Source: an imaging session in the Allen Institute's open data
# Somatostatin cells in one patch of visual cortex share a gap at vertical and rise and fall together

An inhibitory cell that pools the activity of its neighbours might be expected to treat all stripe orientations alike. The somatostatin (Sst) interneurons in this patch of mouse primary visual cortex did not. Most were clearly tuned, and between them their preferences covered only three of the four orientations shown. Just one of 48 cells preferred slowly drifting vertical stripes. When the stripes moved fast, the weak spot moved from vertical to the obliques.

The cells also rose and fell together. When the mouse so much as fidgeted, their response to most strong patterns doubled, yet movement in front of a blank screen left their average activity unchanged. The picture chose which cells answered, and a signal common to all of them accounted for about half the variation from one showing to the next. All of this comes from one hour in one mouse.

## The circuit and the experiment

Other work has established the outline of the circuit. Sst cells are excited mainly by nearby pyramidal neurons, and many send inhibition back onto pyramidal dendrites. They and a second class of interneuron, the VIP cells, inhibit each other. VIP cells favour faint patterns and Sst cells strong ones, so the balance between the two is thought to set how much the cortex amplifies its input (Millman et al., 2020, eLife).

Here a three-month-old male mouse, whose Sst cells made the calcium indicator GCaMP6f, watched drifting gratings with no task to perform. Each lasted two seconds, followed by one second of grey, and moved in one of eight directions. One block varied contrast from 5 to 80% at a drift rate of one cycle per second (1 Hz). Another varied the rate from 1 to 15 Hz at 80% contrast. Both blocks were repeated after six minutes of grey screen, giving 1,120 trials including 28 blanks. Below, "slow" means 1–2 Hz and "fast" means 8–15 Hz, both at 80% contrast.

Eight planes, 400 µm wide and 60 to 386 µm deep, were each imaged 9.5 times a second. They held 51 distinct cells with measurable activity, of which 48 clearly depended on the stimulus. All but four of those lay above 300 µm. About a hundred other candidate cell bodies, mostly small and dim, gave too little signal to judge. One structure that fired as a unit through five planes looked like the trunk of a stray labelled pyramidal neuron and is left out.

The 80%, 1 Hz grating, averaged over directions, brightened the median cell by about 70%. That response counts as 1 for each cell, and the population response is the average across cells on this scale.

## Tuned cells leave a gap at vertical

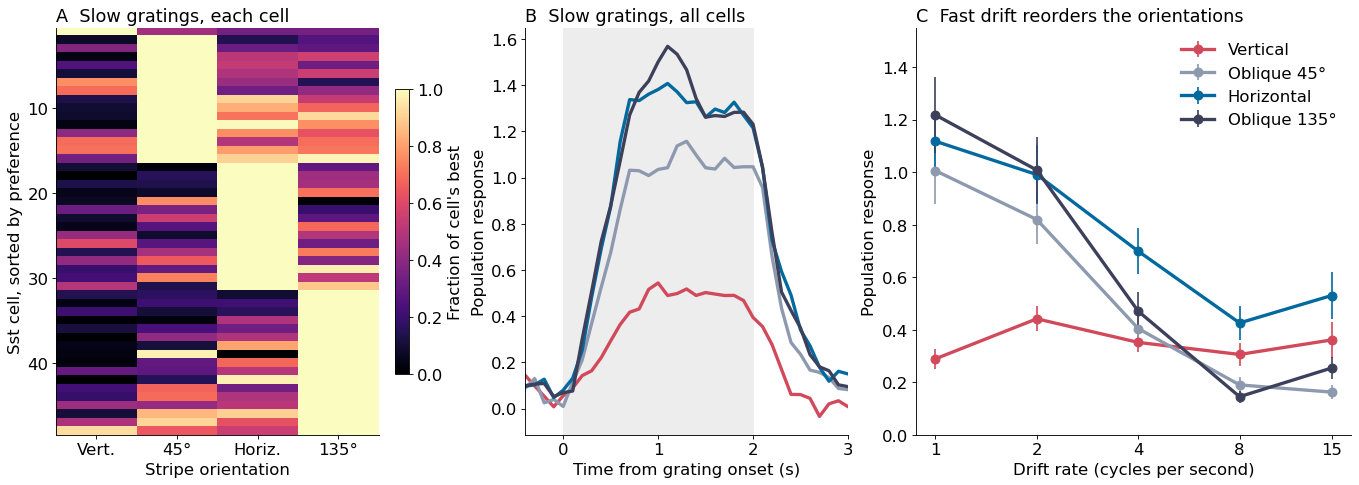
Panel A shows each cell's response to slow gratings. Fifteen cells preferred one oblique, 17 the other and 15 horizontal. One preferred vertical, where an even split would give twelve, and for 30 cells vertical was the worst orientation. The population response to vertical was 38% of the average for the other three (95% interval 33–43%; panel B).

The tuning was substantial. With preference taken from one half of the session and tested in the other, the median cell gave 35% as much response at right angles to its best orientation. Thirty-nine cells kept the same preference in both halves. The shared gap does not account for all of this selectivity, because 15 cells significantly favoured one oblique over the other and 21 the reverse. Together the cells identified the orientation of a slow grating on 99% of held-out trials, against 25% by chance. Direction mattered less: reversing the best motion left 74% of the response. Millman and colleagues, who imaged Sst cells in layer 4 and used a different measure, described their orientation selectivity as weak.

The gap was present in all four blocks (34–45%), and both when the mouse was still (44%) and when it moved (28%). The mouse moved about equally for all orientations. The gap also appeared at every depth in the neuropil, the mesh of labelled axons and dendrites between cell bodies (23–52%). Pooling all 161 candidate cell bodies gave 34%, so it does not come from picking the clearest cells. Of the two vertical gratings, the one moving back to front was weaker, at 0.30 against 0.55.

The probable mechanism is inheritance. Cells that draw on the same local pyramidal population will share any bias in it, and a firing threshold will enlarge that bias. But pyramidal cells were not recorded, and the usual account of mouse visual cortex has both horizontal and vertical over-represented (summarised by Wiesbrock et al., 2022, Frontiers in Cellular Neuroscience). The gap may therefore belong to this spot in the visual field, or to this animal. Astigmatism, or eye movements that follow sideways drift, could also weaken vertical stripes, and neither was measured.

## Fast drift takes away the obliques

Overall the cells liked slow motion, and 42 of 48 responded best at 1 or 2 Hz. Relative to 1 Hz, the population gave 90% at 2 Hz, 53% at 4 Hz, 29% at 8 Hz and 36% at 15 Hz.

That average hides a reversal, seen in panel C above. Going from slow to fast, the two obliques kept only 18 and 19% of their response. Horizontal kept 45%, and the already weak vertical response kept 91%. Horizontal and vertical together were thus 0.7 times as effective as the obliques at slow rates, but 2.2 times as effective at fast rates (interval 1.7–2.7). The fast figure was 2.2 in each of two blocks half an hour apart. Forty-three cells shifted in this direction, and the number preferring horizontal or vertical rose from 16 to 36, most of them choosing horizontal. The neuropil reversed too, though less sharply, from 0.6 to 1.3.

In this patch, an Sst cell's orientation preference therefore often depended on the speed used to test it. One guess is that the cells sum two inputs: a strong, slow one that includes the obliques, and a weaker one, aligned with horizontal and vertical, that tolerates speed. The reversal also argues against a plain loss of vertical contrast in the eye, since fast vertical stripes did better than fast obliques. An effect of how the monitor draws fast motion cannot be excluded.

The shallowest cells seemed the most restricted to slow motion. At 4 Hz the median cell kept 31% of its 1 Hz response at 60–100 µm, 44% at 144–192 µm and 65% deeper down. But shallow cells also gave the largest signals, and once that was allowed for, no reliable link with depth remained (rank correlation 0.14, p = 0.3).

## Responses to most strong patterns double when the mouse fidgets

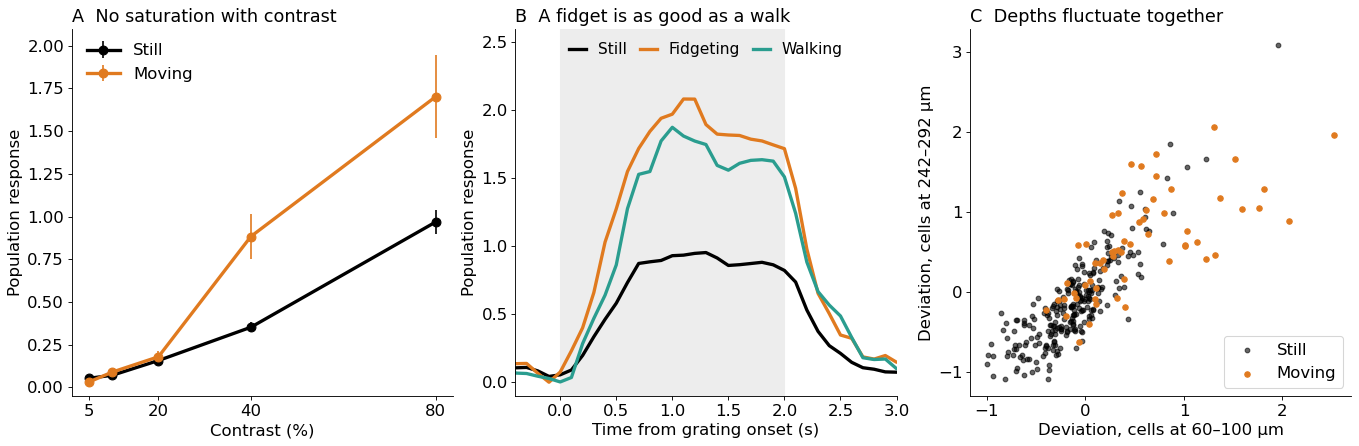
As expected for this cell type, every one of the 48 cells responded most at the highest contrast, and none was significantly suppressed at any contrast. Contrasts of 5, 10, 20 and 40% gave 5, 7, 15 and 40% of the response at 80%. There was no sign of saturation.

This mouse hardly ran. It was still on 935 trials and walked on 61, nearly all in the second half, at a median of about 4 cm/s. On the remaining 124 it fidgeted, shifting the wheel at about 0.7 cm/s with little forward progress. For gratings that drove the cells well, the response was 1.9 times as large during walking (interval 1.6–2.2) and 2.0 times during fidgeting (1.8–2.2; panel B). Sliding the movement record in time never produced a factor above 1.4. All 48 cells increased, 46 of them significantly, with no dependence on depth.

Movement in the second before a grating appeared already predicted a 1.7-fold response, so the effect is not simply a strong grating startling the mouse. The boost was brief. It had gone 6–12 seconds after the wheel stopped.

Faint patterns gained little. At contrasts of 20% or less the response was 0.12 when moving and 0.09 when still, an insignificant difference, though responses this small could hide a modest multiplication. At 40% it was 0.88 against 0.35 (panel A). During the long grey screen the mouse moved for 97 seconds, and activity averaged 0.03 then and 0.05 at rest. That also makes it unlikely that shaking of the brain produced the boost.

The size of a response did not decide whether it grew. Fast gratings drew only about 0.2 in the still mouse, yet movement went with a 2.3-fold increase (1.8–2.9). Slow vertical gratings drew nearly twice as much and showed no clear increase (factor 1.1, interval 0.9–1.4), although only 12 of them caught the mouse moving. This is why the gap at vertical deepened during movement.

Locomotion is known to raise Sst responses to large stimuli (Dipoppa et al., 2018, Neuron) while doing little to these cells in darkness (Pakan et al., 2016, eLife). Dipoppa and colleagues also found an increase on a grey screen, which was absent here, perhaps because this mouse moved so gently. Since a fidget worked as well as a walk, the likely cause is the arousal that accompanies both, though the pupil was not measured. Arousal could strengthen the pyramidal drive to Sst cells, more for some patterns than for others. If movement mainly made VIP cells silence Sst cells, the responses should have fallen.

## A shared gain runs through the whole patch

Identical gratings drew very different responses. For effective gratings, the middle 80% of trials ranged from 0.33 to 1.88 times that grating's average. Wheel movement explained 31% of this variance, and even in the still mouse the range was fivefold.

The cells made these swings together. For slow gratings, trial-to-trial deviations correlated at 0.38 for the average pair, at 0.34 on still trials, and at zero when trials were shuffled. On blank and 5% trials the figure was only 0.08. Distance hardly mattered, with 0.40 for pairs less than 100 µm apart across the cortex and 0.37 for pairs beyond 300 µm. The 12 cells at 60–100 µm and the 16 at 242–292 µm, too far apart to share light, correlated as groups at 0.84 (panel C above).

The shared signal behaved like a gain, meaning a factor that multiplies each cell's usual response. One such factor, estimated from the other cells, predicted 49% of the median cell's trial-to-trial variance on held-out trials. Adding a common amount regardless of the stimulus predicted 37%, and multiplication did better in 44 cells, although an indicator that exaggerates large responses would favour that outcome. The gain had a short memory: it correlated at 0.37 between gratings 3 seconds apart, 0.17 at 15 seconds and close to zero at 45 seconds.

At first sight the cells formed teams, because similarly tuned pairs correlated at 0.48 and dissimilar pairs at 0.27. But a common gain produces just this pattern, by moving whichever cells are active at the time. Once it was allowed for, the link between tuning and shared variability fell from 0.48 to 0.07 in rank correlation. Near neighbours kept an excess correlation of at most 0.05 over distant pairs, mainly within a plane, where they can share light. No large separate groups stood out.

The probable source is a fluctuating brain state acting on the excitatory network that all these cells sample. The wheel would report only part of that state.

## The response builds over about half a second

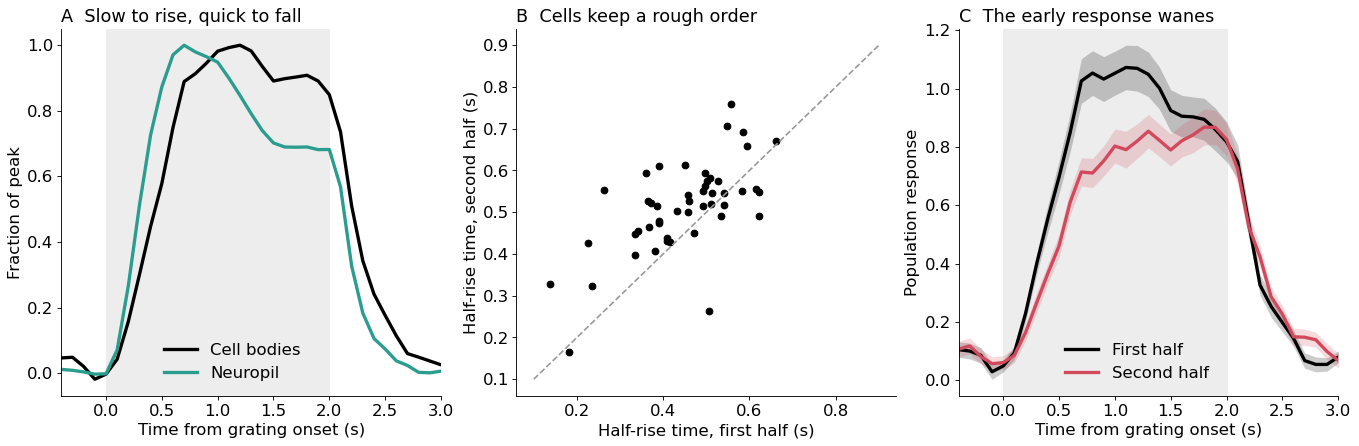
The population's calcium signal began to rise within about 0.2 seconds of a slow grating's onset, but did not peak until about 1.2 seconds. The median cell took 0.49 seconds to reach half its peak, and the middle 80% of cells took 0.35 to 0.59 seconds. The signal was still at 89% of peak near the end of the grating, then halved within about 0.25 seconds of its disappearance (panel A).

Much of this slowness belongs to calcium, which accumulates in a cell body as it fires. Allowing for the signal's decay suggests that firing reached half its peak at about 0.25 seconds, peaked near 0.6 seconds and then sagged. The neuropil, whose signal clears faster, followed much the same course. It reached half its peak in 0.29 seconds and later sagged to 69%.

The cells' signals rose in a roughly repeatable order. Their half-rise times correlated at 0.59 between the two halves of the session (panel B), and at 0.84 among the 14 cells with the largest signals. The order showed no overall relation to depth, brightness or response size, or to how quickly each cell's signal faded.

Excitatory synapses onto Sst cells are known to strengthen during a train of spikes, which delays the inhibition these cells deliver (Stachniak et al., 2023, Journal of Neuroscience, in somatosensory cortex). Such facilitation could contribute to the build-up, and differences in its strength could set the order. Without pyramidal cells for comparison, that remains a guess.

## Over the hour, the start of the response wears down

Repeating an orientation from one grating to the next had little effect. In the still mouse, a grating that followed one of the same orientation drew 0.81 of its session average, and one that followed the perpendicular orientation drew 0.79.

Over the hour there was a change (panel C above). For slow gratings in the still mouse, the early response, from 0.3 to 1 second, fell in the second half to 72% of its first-half size (interval 60–85%). The late response, from 1.5 to 2.2 seconds, averaged the same in both halves (100%, interval 84–118%). The median half-rise time, over all slow trials, lengthened from 0.46 to 0.52 seconds.

The halves hide an uneven course. Both parts dropped by about 30% from the first block to the second. Only the early part fell further, ending at about half its starting size, against four-fifths for the late part. Adaptation to contrast may contribute, because the same 80%, 1 Hz grating drew about a quarter less in the blocks where every grating was strong, although those blocks always came second.

The focus drifted, enough to change the resting brightness of most cells more than twofold between the first and last minutes. That is unlikely to explain the early loss, which was as large in the 16 cells whose brightness was similar in both halves. The finding is nonetheless narrow. Moderately effective gratings showed no clear early loss, and on moving trials both parts fell by about a fifth.

A plausible cause is habituation of the burst of excitation that a strong grating evokes at onset, although a slow decline in alertness could look the same. Across days, Sst cells in layer 4 become more responsive to a familiar grating (Hayden et al., 2021, Journal of Neuroscience). No such growth appeared within this hour of mixed gratings.

## What this suggests about the circuit

In this mouse, Sst activity was roughly a stable, tuned response multiplied by a common factor that changed over seconds. It was greatest when a pattern was strong and slow and the animal was stirring. That suits a brake that leaves faint signals largely alone and engages when the cortex is driven hard.

The brake was not applied evenly. Slow vertical stripes and fast oblique ones recruited far less of it than other patterns of the same contrast. If local pyramidal cells share those biases, Sst inhibition is simply tracking excitation. If they do not, these patterns partly escape dendritic inhibition here. Recording both cell types in the same patch would tell the two apart.

